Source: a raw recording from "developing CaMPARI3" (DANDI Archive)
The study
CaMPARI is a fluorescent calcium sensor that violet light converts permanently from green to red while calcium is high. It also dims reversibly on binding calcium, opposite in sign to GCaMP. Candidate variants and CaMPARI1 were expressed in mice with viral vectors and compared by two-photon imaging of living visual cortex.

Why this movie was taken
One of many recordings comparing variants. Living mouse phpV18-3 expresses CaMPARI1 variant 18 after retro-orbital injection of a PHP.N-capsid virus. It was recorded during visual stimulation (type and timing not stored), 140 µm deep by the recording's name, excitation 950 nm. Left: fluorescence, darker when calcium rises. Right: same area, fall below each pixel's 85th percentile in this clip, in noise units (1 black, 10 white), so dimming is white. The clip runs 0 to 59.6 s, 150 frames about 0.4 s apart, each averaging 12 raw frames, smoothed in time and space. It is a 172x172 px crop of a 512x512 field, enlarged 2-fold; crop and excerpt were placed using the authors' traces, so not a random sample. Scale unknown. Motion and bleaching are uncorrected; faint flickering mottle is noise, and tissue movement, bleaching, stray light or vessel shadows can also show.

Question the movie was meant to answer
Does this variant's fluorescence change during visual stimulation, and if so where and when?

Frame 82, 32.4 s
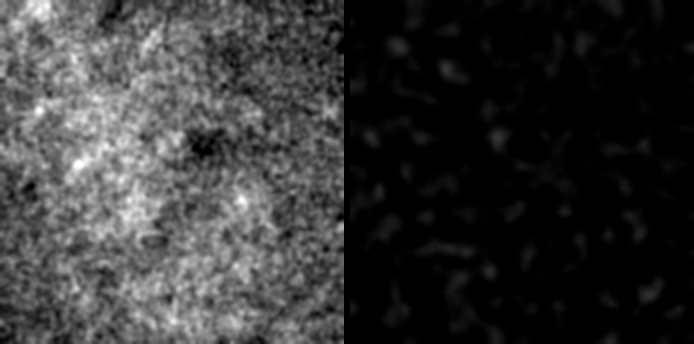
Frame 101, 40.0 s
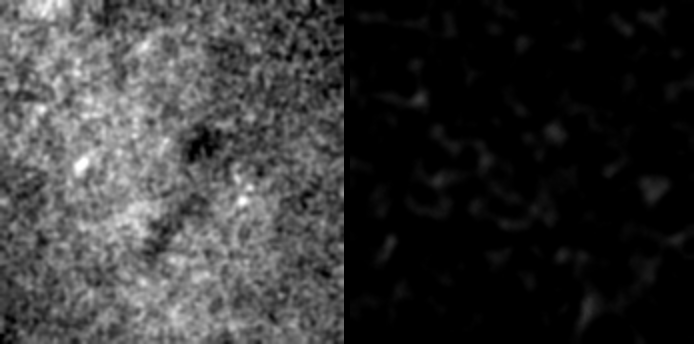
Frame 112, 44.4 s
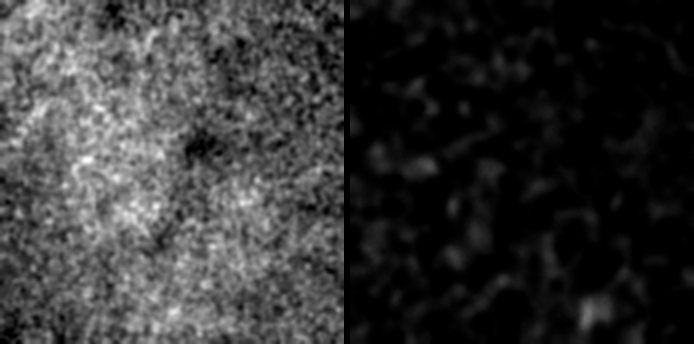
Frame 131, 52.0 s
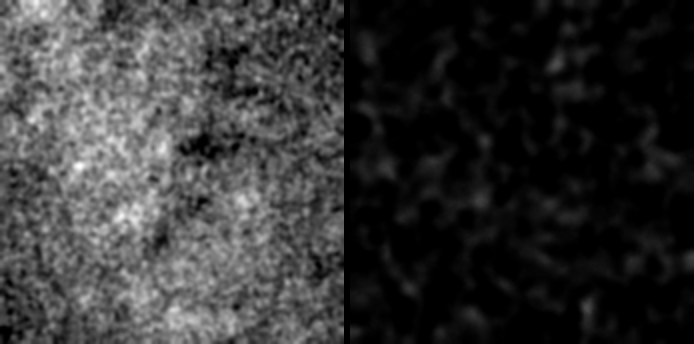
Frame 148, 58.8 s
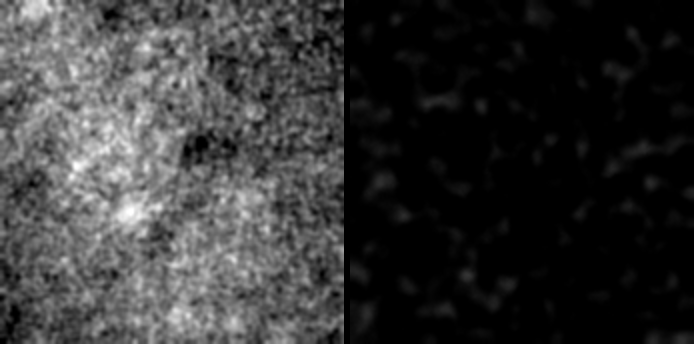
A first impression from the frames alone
One soma-sized patch dims for more than 20 s, then recovers fully. Seen: dimming starts near 34 s, holds in one place from about 37 s, deepens to about 9% at 43.6 s and is back to baseline by about 58 s. It is the strongest and longest local dimming in the clip, with no measurable sideways slide and no bright flank. Established: CaMPARI dims reversibly when it binds calcium, and bleaching would not recover. Inference: a sustained calcium rise in an out-of-focus soma, a cluster of dendrites or an astrocyte. A slow local shift in depth remains the main rival.

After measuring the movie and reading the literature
One faint patch darkens, then nearly recovers
In one of one recorded events in living mouse visual cortex, a faint spot about the size of a cell body darkened for roughly 15–20 seconds and nearly recovered; a calcium rise is the likeliest cause but is untested, and fine detail across the whole view also faded slightly at the same time, so a change of focus or a blood vessel may be responsible.

Unfavourable results first. The cause of this dip cannot be tested here: there are no stimulus times, depth stack, cell markers or full-length recording. The depth check that could be run came out partly against a pure calcium reading. Fine contrast elsewhere in the crop falls by 5–9% at the trough and mostly returns, and 3 of 10 bright neighbours dim by 2.5–3.3%. The first reader named following an independent depth estimate as a refutation; that is partly met.

Seen. One patch (1 of 1 event) darkens from about 34–36 s, sits on a shelf, reaches 8% below its ring at 43.6 s (11% in the core), and climbs to within 1% by the last 3 s. The last 6 s still average 1.8% low, so 'nearly recovered' is fairer than 'fully'. It falls below all 241 control patches, and exceeds twice any other dimming or brightening in the crop.

Could processing have made it? The 12-frame averaging and 0.4 s smoothing correlate noise over about 1 s, far less than 15 s, and my traces use the left panel, not the percentile-based right one. Excerpting does matter: crop and excerpt were placed to contain the clearest dip, so its presence says nothing about frequency, and the clip ends before full recovery. Motion was uncorrected; whole-field slide is excluded, a small local one is not.

Inferred. Calcium-linked dimming of one faint or out-of-focus cell is most likely, about 50%. All 6 cells measured in the 5 other movies dim reversibly by 11–19% raw, with a similar footprint for the compact ones. The half-depth stretch of 14–16 s is matched by 0 of 6, but 4 of 6 raw traces, or 2 of 6 ring-corrected ones, stay more than 3% down at least as long, because dips follow one another. Several merged responses with slow unbinding would fit the shelf and trough. The claim covers this patch only, and neuron, dendrites or astrocyte are not distinguished.

Rivals. A whole-plane focus shift alone is unlikely: a 10% admixture lowers contrast more than seen yet produces dips of at most 1.5%, not 4.6–6.0%. Local deformation, or a capillary in a patch that becomes darker than its surroundings, remains open.

Standing. The nearest paper opened, PMC9871923, already reports reversible CaMPARI dimming in mouse V1. What is left is one somewhat long example of unproven cause. No CaMPARI3 paper was found.

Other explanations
1. Focus or local tissue change (about 22%). For: contrast fall of 4.9 +/- 0.8% over 37–53 s, 5–9% at the trough, mostly recovering; held-out contrast correlates with patch brightness, r = 0.66 whole crop, 0.36 nearby; 3 of 10 bright neighbours dim. The bright spot 7.6 px away falls 4.8%, but it lies inside the dip's own profile, so it is not independent. Against: the pattern hardly changes (pre-dip vs lag-matched pre-pre correlation 0.828 vs 0.821 nearby, 0.865 vs 0.869 whole crop); a 10% admixture control lowered contrast by 0.14, more than seen, and 10% gives local dips of at most 1.5% in 100 simulations, against 4.6–6.0% observed; about half replacement is needed. The simulation uses this plane's own texture, so a bright structure just above or below is not covered. A whole-plane shift alone is unlikely; local deformation is open.
2. Capillary change or vessel shadow (about 15%). For: at trough the core (207) is darker than its ring (about 221); capillary-sized; no vessel label. Against: central gap steady (-29.0 to -28.2). The second gap moved from -27.3 to -24.6 and -23.5, within about 1.6 of its SD and without recovery.
3. Noise or selection (about 3%). Against: checks.
4. Bleaching or whole-field slide (under 2%). Against: recovery, flat global signal, shift <=0.25 px.
5. Other, e.g. pH or moving material (about 8%): untested.

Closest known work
PMC9871923 (opened, passages), the nearest: CaMPARI1 and CaMPARI2 dynamic recording in mouse V1 at 950 nm, 30 Hz, 512 px. Same: reversible fluorescence decreases in some neurons during visual stimulation. Differs: original sensors, local AAV, 4 s gratings with 4 or 8 s gray, measured per stimulus. Left as new: only one longer dip in one unresolved patch, of unproven cause; not a new phenomenon.
PMC6202339 (opened, passages): CaMPARI2 in mouse V1; says CaMPARI1 unbinds calcium slowly. Differs: sensor, resolved cells.
PMC10570384 (opened, passages): CaMPARI photoconversion snapshots in cortex; PHP.N-SYN1 vector for a cre-dependent CaMPARI2. Not this dimming.
PMC7758506 and PMC4632942 (opened, passages): astrocyte calcium in mouse cortex in vivo with other sensors; make an astrocyte possible, do not test it.

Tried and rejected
- First contrast index was partly circular (reference = frames 1–80). With held-out references and in annuli a smaller fall remained, so it is kept as evidence against.
- Local registration around the patch: failed its own control in most windows, so its near-zero shifts count for little.
- Pixels sharing the waveform: best r = 0.70 at (87,143), near the 99.9th percentile (0.65); no clear partner.
- Stimulus-like rhythm before the dip: autocorrelation within +/-0.2, none found; no positive control, so weak.
- True dF/F: fitted offsets of 62–148 counts disagree between movies; not used.
- First duration comparison had inconsistent baselines; redone with one rule.

